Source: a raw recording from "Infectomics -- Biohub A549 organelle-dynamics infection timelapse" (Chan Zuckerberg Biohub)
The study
Live A549 human lung adenocarcinoma cells were imaged over time on Mantis, a combined label-free and light-sheet microscope, in three wells: uninfected (no virus or vehicle), dengue virus at MOI 5, and Zika virus at MOI 5. There were 81 fields per condition. The collection pairs fluorescent reporters with label-free images during infection.

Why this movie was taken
It is one of many control fields, not selected for any event. Left panel: CAAX-mScarlet (plasma membrane, green) and H2B-IFP (nucleus, magenta). Right panel: label-free phase of the same field, one plane. 11 frames, 120 min apart, from 5 h to 25 h after the other wells were infected (taking the archive's 'hours post perturbation' as the first frame); 0.260 µm per pixel. Fluorescence is a projection that may not span the whole cell depth, shown with gamma 0.7 and fixed contrast; the brightest parts can saturate. Bleaching, drift and focus are uncorrected. Fields of one well can overlap, so they are not independent replicates.

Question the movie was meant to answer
Without virus, how do the cells' outlines, nuclei, number, arrangement and label-free texture behave over these 20 h, as a reference for the infected wells?

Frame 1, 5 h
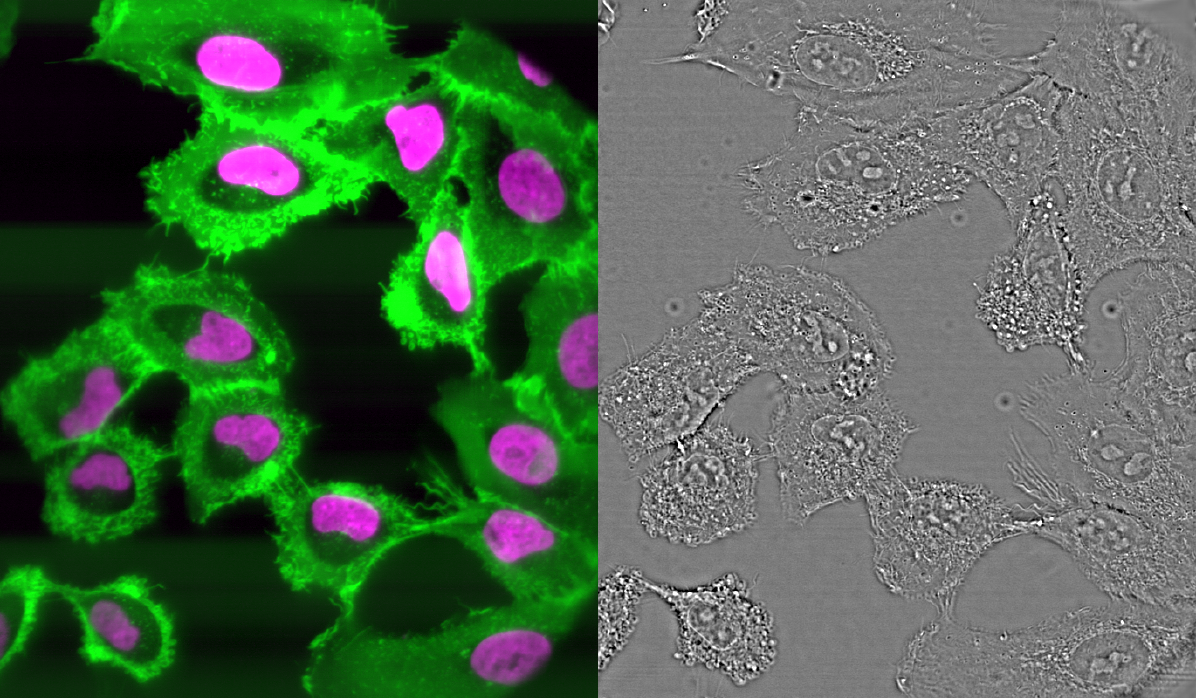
These A549 cells are an adherent, epithelial-derived lung cancer line that spreads, crawls, makes loose contacts and divides, in other cultures roughly once a day. CAAX-mScarlet is a lipid-anchored reporter that sits mainly on the inner face of the plasma membrane, so it marks edges, protrusions and contacts. H2B-IFP is built into chromatin and reports nuclear shape and mitosis. Phase needs no label and shows nucleoli and cytoplasmic granules, probably a mix of lipid droplets, lysosomes and other vesicles. Dengue and Zika replicate on remodelled ER, so this uninfected well shows how much change growth and movement alone can cause.

At 5 h the cells form a subconfluent network of about 17 nuclei around open substrate. They are well spread, and their free margins bristle with filopodia and probably retraction fibres. CAAX signal rises where neighbours meet, from apposed or overlapping membranes. It also marks small intracellular puncta, probably endocytic or secretory membrane. Several nuclei are indented beside a CAAX-poor zone where the Golgi and centrosome may lie, though the projection may miss membrane there. All clearly visible nuclei are in interphase, with smooth outlines and prominent nucleoli, and no cell is obviously dying. Reporter brightness varies between cells, probably reflecting expression level.

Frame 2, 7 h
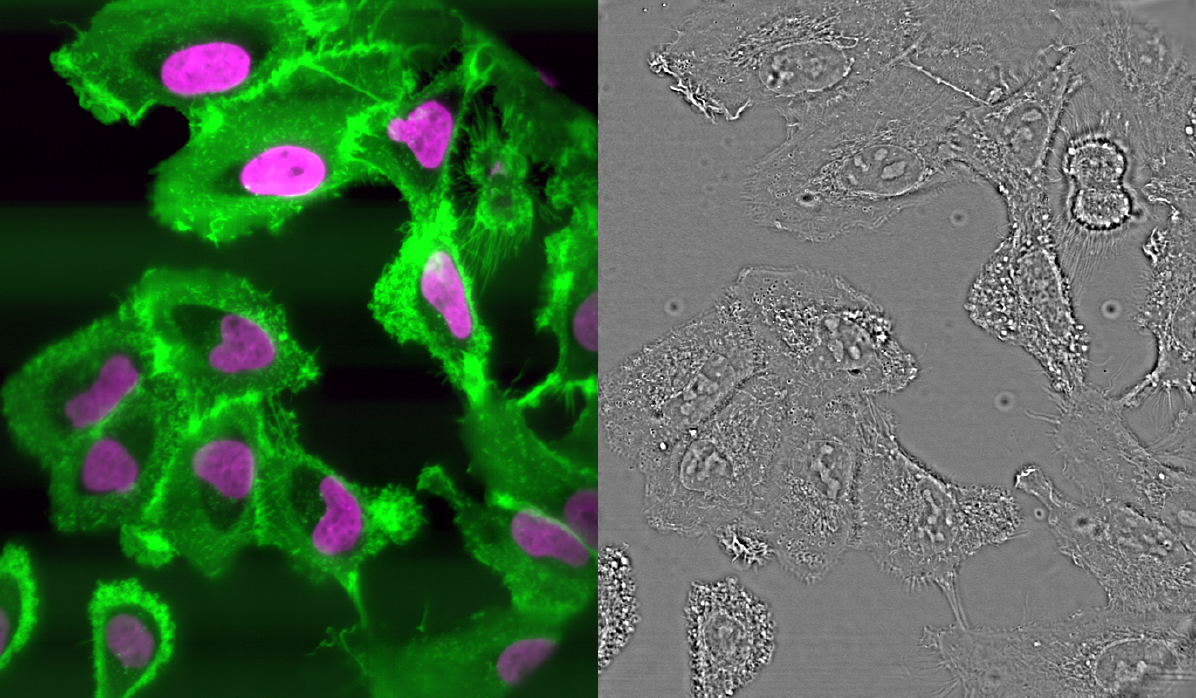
A cell at the upper right has entered mitosis and reached cytokinesis within this interval. At 5 h it was spread, with a large oval interphase nucleus. Now phase shows a rounded, refractile dumbbell pinched by a cleavage furrow, presumably through actomyosin ring contraction. CAAX-marked retraction fibres radiate from it to the substrate; in other cells such fibres hold the mitotic cell and guide respreading. H2B shows only a faint patch, probably because the projection misses chromatin in a taller cell, so it cannot confirm segregation.

Interphase cells keep remodelling their contacts. In the lower cluster, neighbours close gaps and CAAX-rich borders form, while one member loses its thin link to a cell on the right and extends a ruffled protrusion toward it. Its nucleus bends, probably under cytoskeletal forces. A bristly upper cell has flattened, and its indented nucleus is now oval. Rounding, furrowing and nuclear deformation therefore occur here without virus.

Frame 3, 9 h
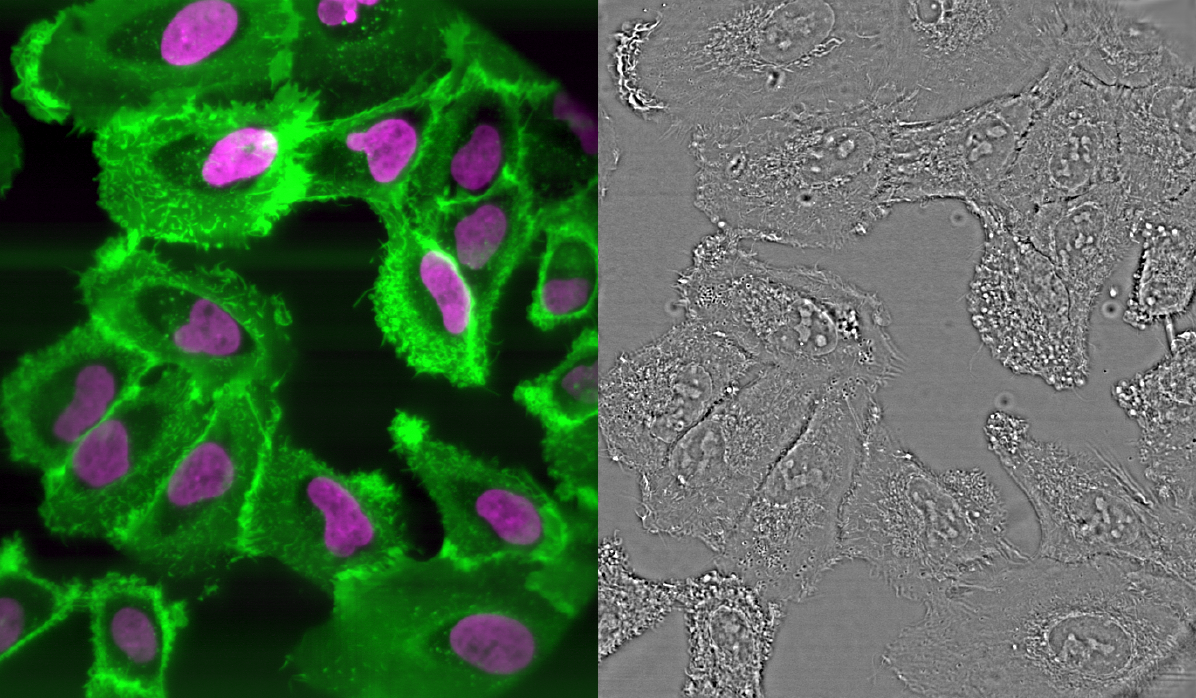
The cell caught in cytokinesis has finished dividing. Two flattened cells now occupy its place, each with one smooth H2B nucleus of similar brightness, and a CAAX-lined border runs between them. Phase shows nucleoli again, so within two hours the daughters probably decondensed their chromatin, rebuilt nuclear envelopes and respread by regaining adhesions. This supports successful segregation, and the faint H2B at 7 h was probably a projection effect.

Contacts are also turning over. The elongated cell beside the daughters has lost its link to cells below and now ends in a blunt, bristly edge crowded with refractile beads, as its surface already was at 5 and 7 h. The upper group and lower cluster touch across their former gap. The large bottom cell has spread up to the cluster, while the lower-right cell, now ending in a refractile, CAAX-rich tip, is still separated from most of it by a channel. The bright upper cell has a rougher surface, and its nucleus lies closer to a CAAX-rich contact.

One nucleus keeps its bud-like lobe at both times, so irregular nuclei occur without virus. At the right edge, two compact cells share a thin strand; they may be sisters, but a retracting contact would look similar.

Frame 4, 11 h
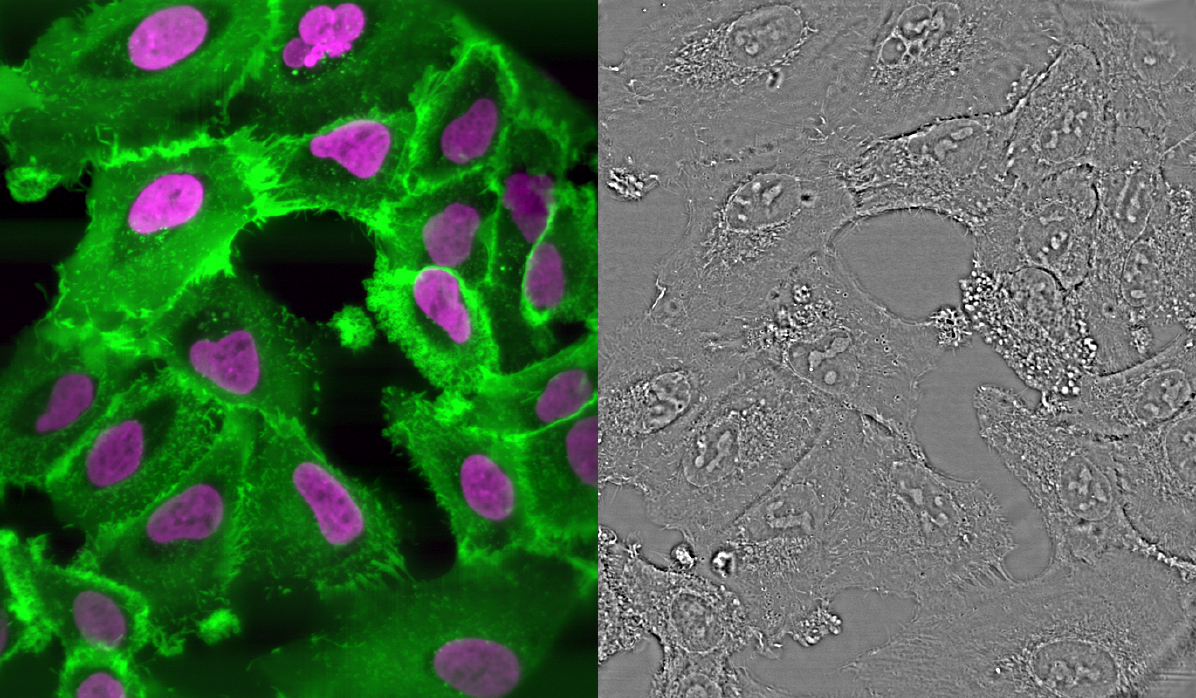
The cells are knitting into a more continuous sheet by spreading rather than by a visible division. The bright upper cell has smoothed and extended toward the left cluster, where a CAAX-rich contact now closes that side of the gap and leaves smaller pockets of bare substrate. At the right, the two compact cells have flattened against neighbours and their thin strand is gone, which leaves their kinship unresolved.

The blunt, bristly cell has shortened and remains crowded with blebs, as it has been since 5 h: CAAX outlines ring-like profiles, and phase shows matching refractile beads. Such blebs usually form when cortical contraction pushes membrane away from weakly attached actin. Because the cell has carried them for at least six hours, and its nucleus is indented but not condensed or fragmented, a persistently contractile, poorly spread state is more likely than early death. The nearby bleb cluster may be its protrusion or shed membrane; the lower-right cell has lost the refractile tip it had at 9 h, so that cell is another possible source.

Near the top, a multilobed nucleus with bud-like or micronuclear bodies has come fully into view; its lobes were already visible at 9 h. Past missegregation is a plausible cause, without virus.

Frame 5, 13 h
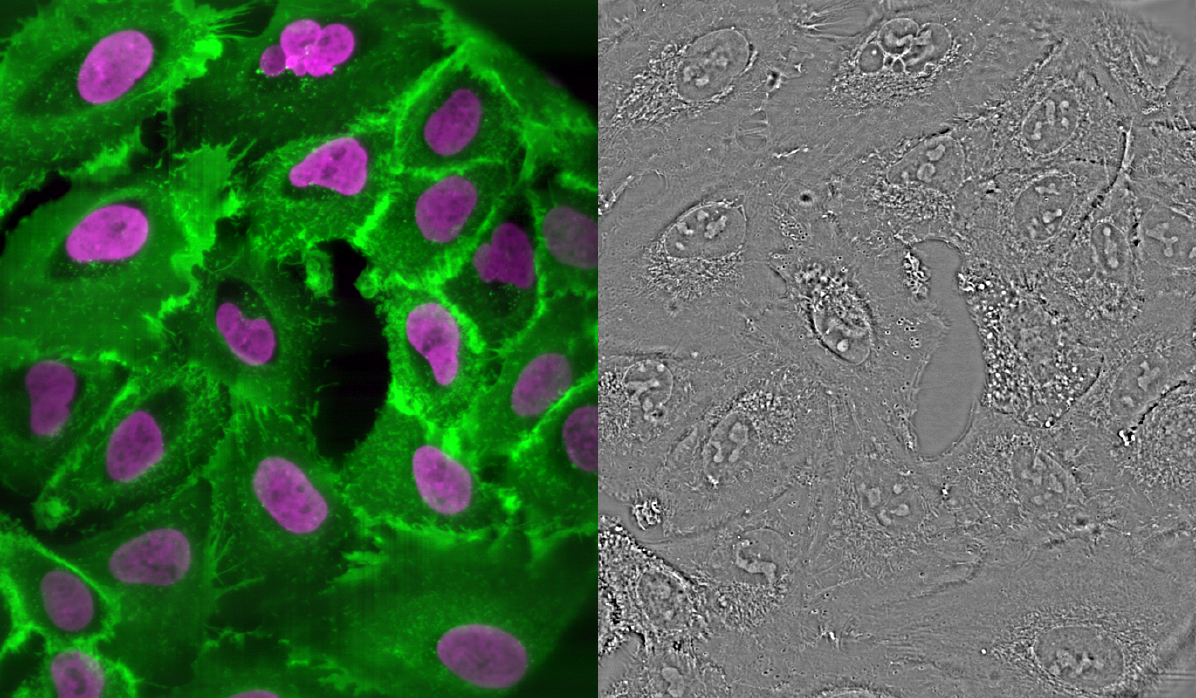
The cells are closing the remaining bare substrate by spreading, with no visible mitosis. The lower-right cell and the central cluster now meet across their former channel, leaving an enclosed hole of roughly 580 µm², and the space above the large bottom cell has also sealed. The hole's smooth, concave margins could reflect tension in edge actin, but no actin is labelled here.

The central cell extends a thin, CAAX-poor sheet up between its neighbours while its nucleus, already indented since 5 h, narrows to a sharper bean shape. The notch faces a compact pocket of granules that stands out in phase and excludes CAAX, probably crowded organelles near the centrosome, so this cell may be reshaping its nucleus as it migrates.

The blebbing cell has broadened against its neighbours but is still covered in refractile beads. Its nucleus remains indented and uncondensed, which weakens the case for early death. The separate bleb cluster now lies beside the upper cells, favouring shed membrane over a protrusion of the blebbing cell, though the connection could have been missed.

The multilobed nucleus persists without fragmenting further.

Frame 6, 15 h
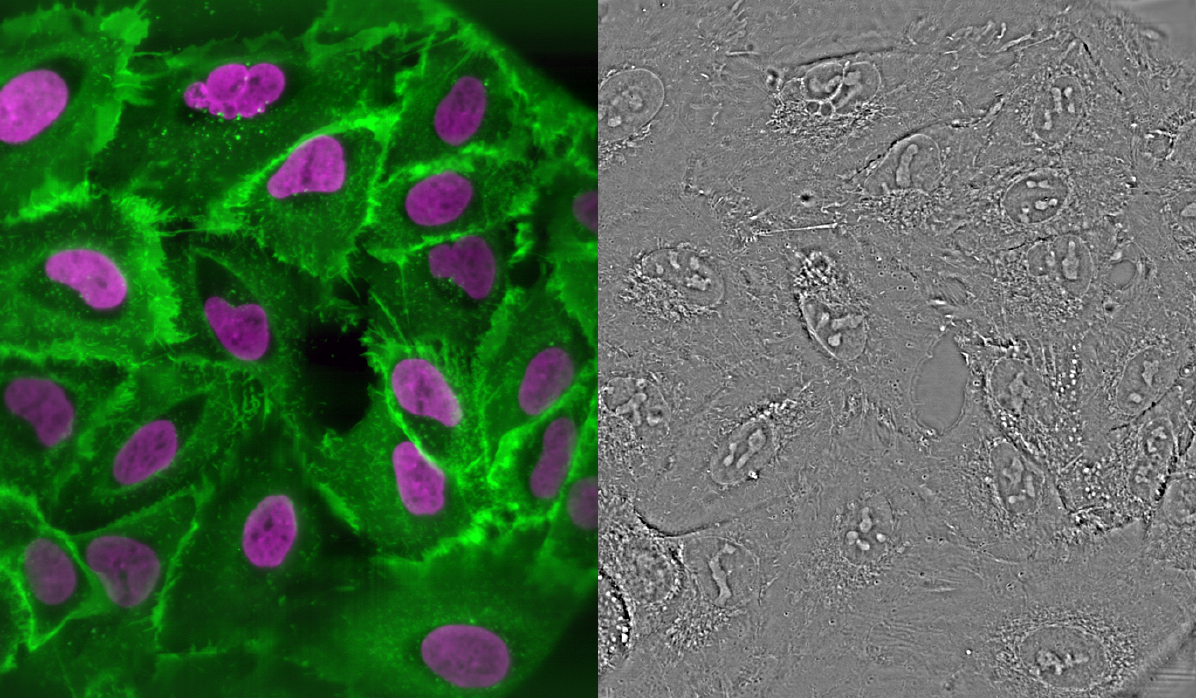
The blebbing cell has recovered: most of its surface beads are gone, its nucleus has smoothed to an oval, and it has flattened with long CAAX-rich fibres reaching toward its upper neighbours. This now argues strongly against early death. Its blebs were probably pulled back as cortex and adhesions re-formed, though some may have been shed. The separate bleb cluster is also gone, perhaps washed away, engulfed or retracted.

The enclosed hole has shrunk to well under half its area in phase, mostly from its upper end, where neighbouring cells advanced with finely spiked margins. Lamellipodial crawling fits these edges better than a contracting actin cable, which weakens the earlier tension idea.

The central cell keeps its notched nucleus and granule pocket, so that arrangement persists for at least two hours. The left cell's formerly oval nucleus is now bean-shaped. The multilobed cell has shifted left with the upper-left cell, and its nucleus shows clearer small buds beside CAAX puncta. No mitosis is visible.

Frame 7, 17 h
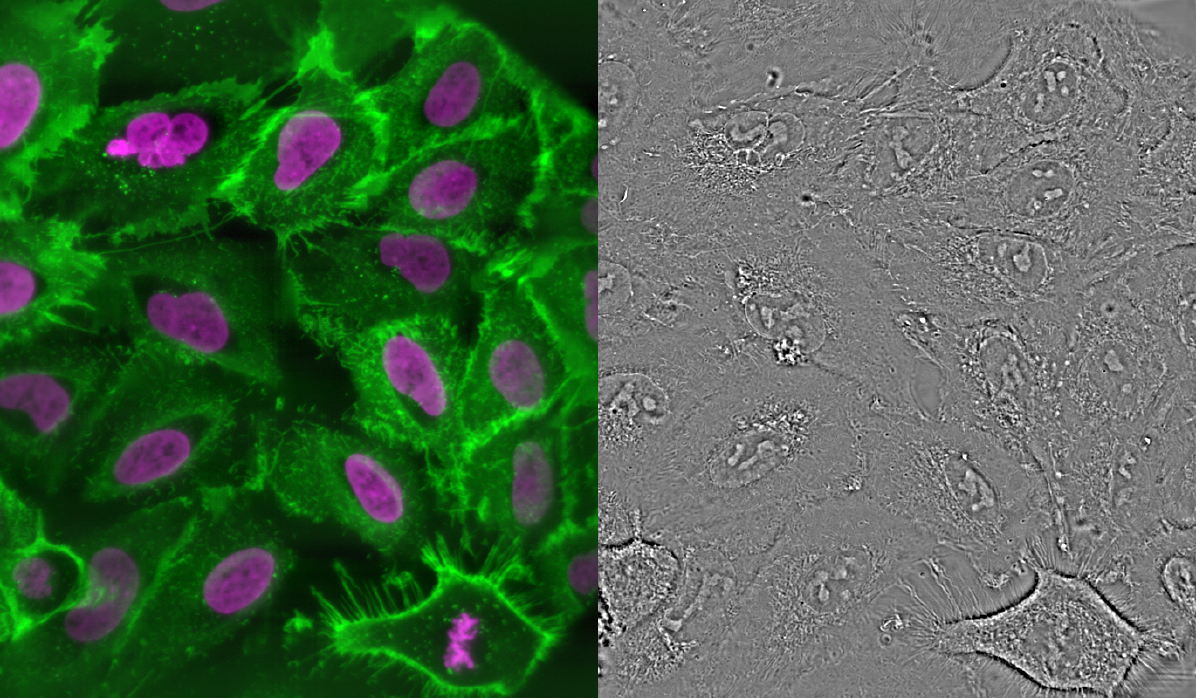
The large bottom cell has entered mitosis. Its smooth oval nucleus at 15 h is now a compact, ragged H2B bar without visible nucleoli, so its chromosomes are condensed and congressing, probably in late prometaphase or early metaphase. Its broad body has pulled in to concave edges, leaving CAAX-lined retraction fibres on the substrate. A lower-left cell has also rounded, with a CAAX ring around small, faint H2B; mitotic entry is possible, but no chromosomes are resolved and shrinkage is not excluded.

Crowding has not stopped migration. The left cell moves away while the multilobed cell slides in above, and a long CAAX strand now spans toward the bright upper cell, probably a stretched former contact. One bud of the multilobed nucleus has become compact and brighter, suggesting local chromatin compaction, though overlap could contribute.

The hole is down to a narrow slit in phase; the larger CAAX-dark area is mostly thin cell. The central nucleus has lost most of its notch, so that indentation is reversible.

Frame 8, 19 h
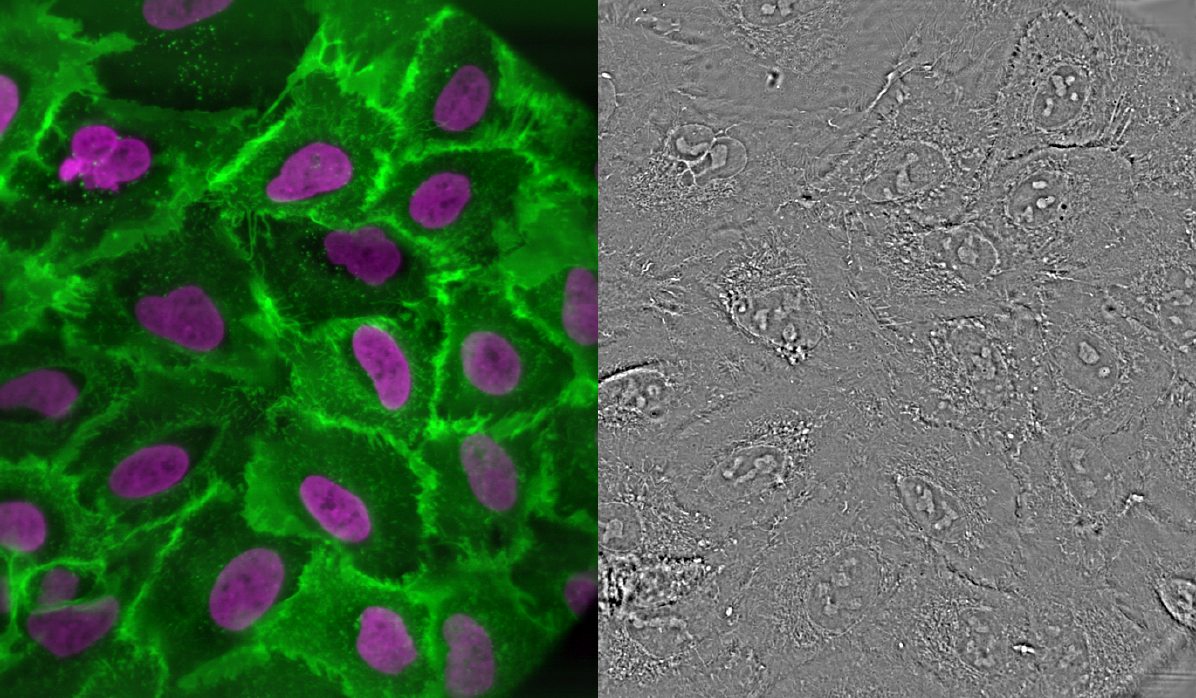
The large bottom cell has completed mitosis within this interval. Its condensed H2B bar is replaced by two smooth, nucleolus-bearing nuclei in spread cells that meet at a CAAX-rich border. Chromosomes therefore separated, decondensed and were re-enclosed while the daughters respread, probably along adhesions marked by the former retraction fibres. A refractile speck between them in phase could be a midbody remnant, though debris is possible.

The surrounding cells have extended into its margins and closed the slit-like hole, forming a nearly continuous sheet. CAAX now traces longer, jagged borders, consistent with more apposed or overlapping membrane; a projection change could contribute. One neighbour sends a broad CAAX-rich sheet leftward, so crawling continues under crowding.

The rounded lower-left cell is now more angular, but CAAX membrane still encloses its small, faint H2B nucleus, and refractile beads crowd its surface. It presses on a flattened neighbouring nucleus, which was bent around it at 17 h, so rounded cells can deform the nuclei beside them. No condensed chromosomes are seen and no matching pair of daughters is resolved, so a division is not shown; blebbing, poor attachment and early death remain possible. The multilobed nucleus has drawn its lobes closer together, still without fragmenting.

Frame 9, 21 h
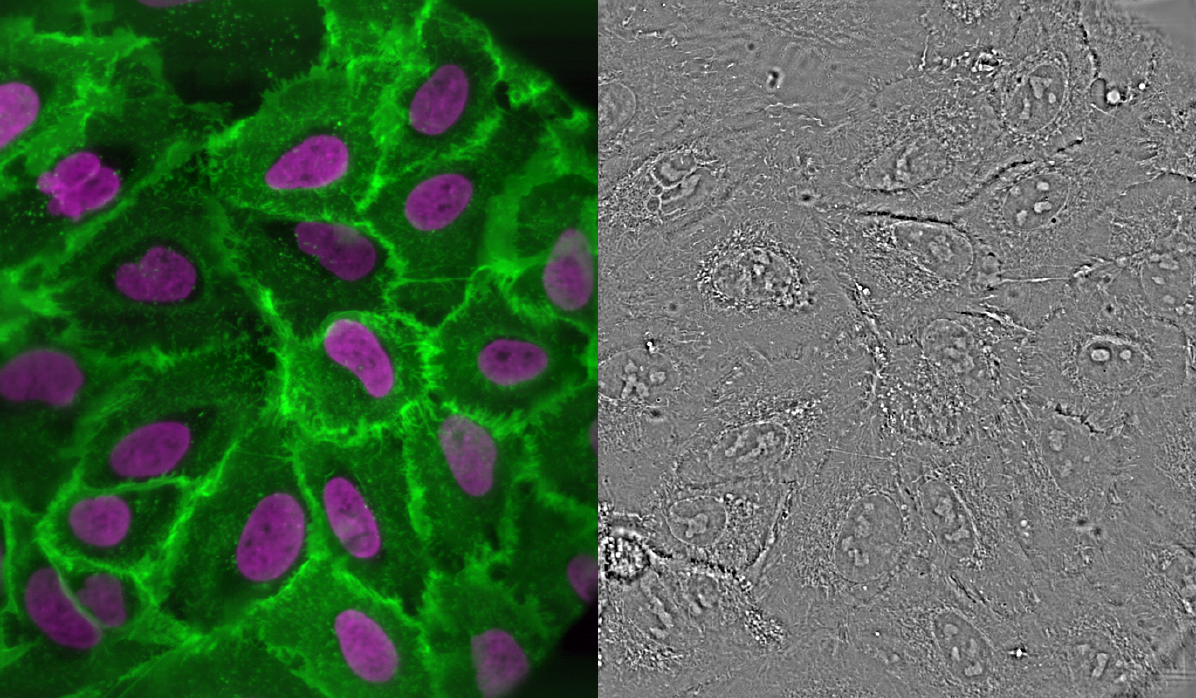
The nearly continuous sheet is still rearranging, with no visible chromosome condensation. The cell below centre has withdrawn the broad CAAX-rich sheet it sent leftward at 19 h, and its lower-left neighbour, with its nucleus, has moved up into that space, so protrusions under crowding can reverse. The left cell, the one with the notched nucleus that sat centrally at 13 h, has extended toward the bright upper cell, where looped CAAX filaments have disappeared. A new taut strand on the right is probably a retraction fibre left by separating membranes.

At lower left, the small, faint H2B nucleus persists. It is lobed, less than half the area of its large neighbour, and lies across a curved CAAX border from it; phase again shows nucleolus-like bodies inside. Its cell has spread out from the rounded form, which favours recovery over rapid death, though its nucleus has not regained normal size or signal. A separate rounded, beaded cell at the edge in phase shows no clear nucleus, so its state is unresolved.

The bottom daughters are moving apart, suggesting independent migration. The left nucleus has a deeper notch again, and the multilobed nucleus is more compact but intact.

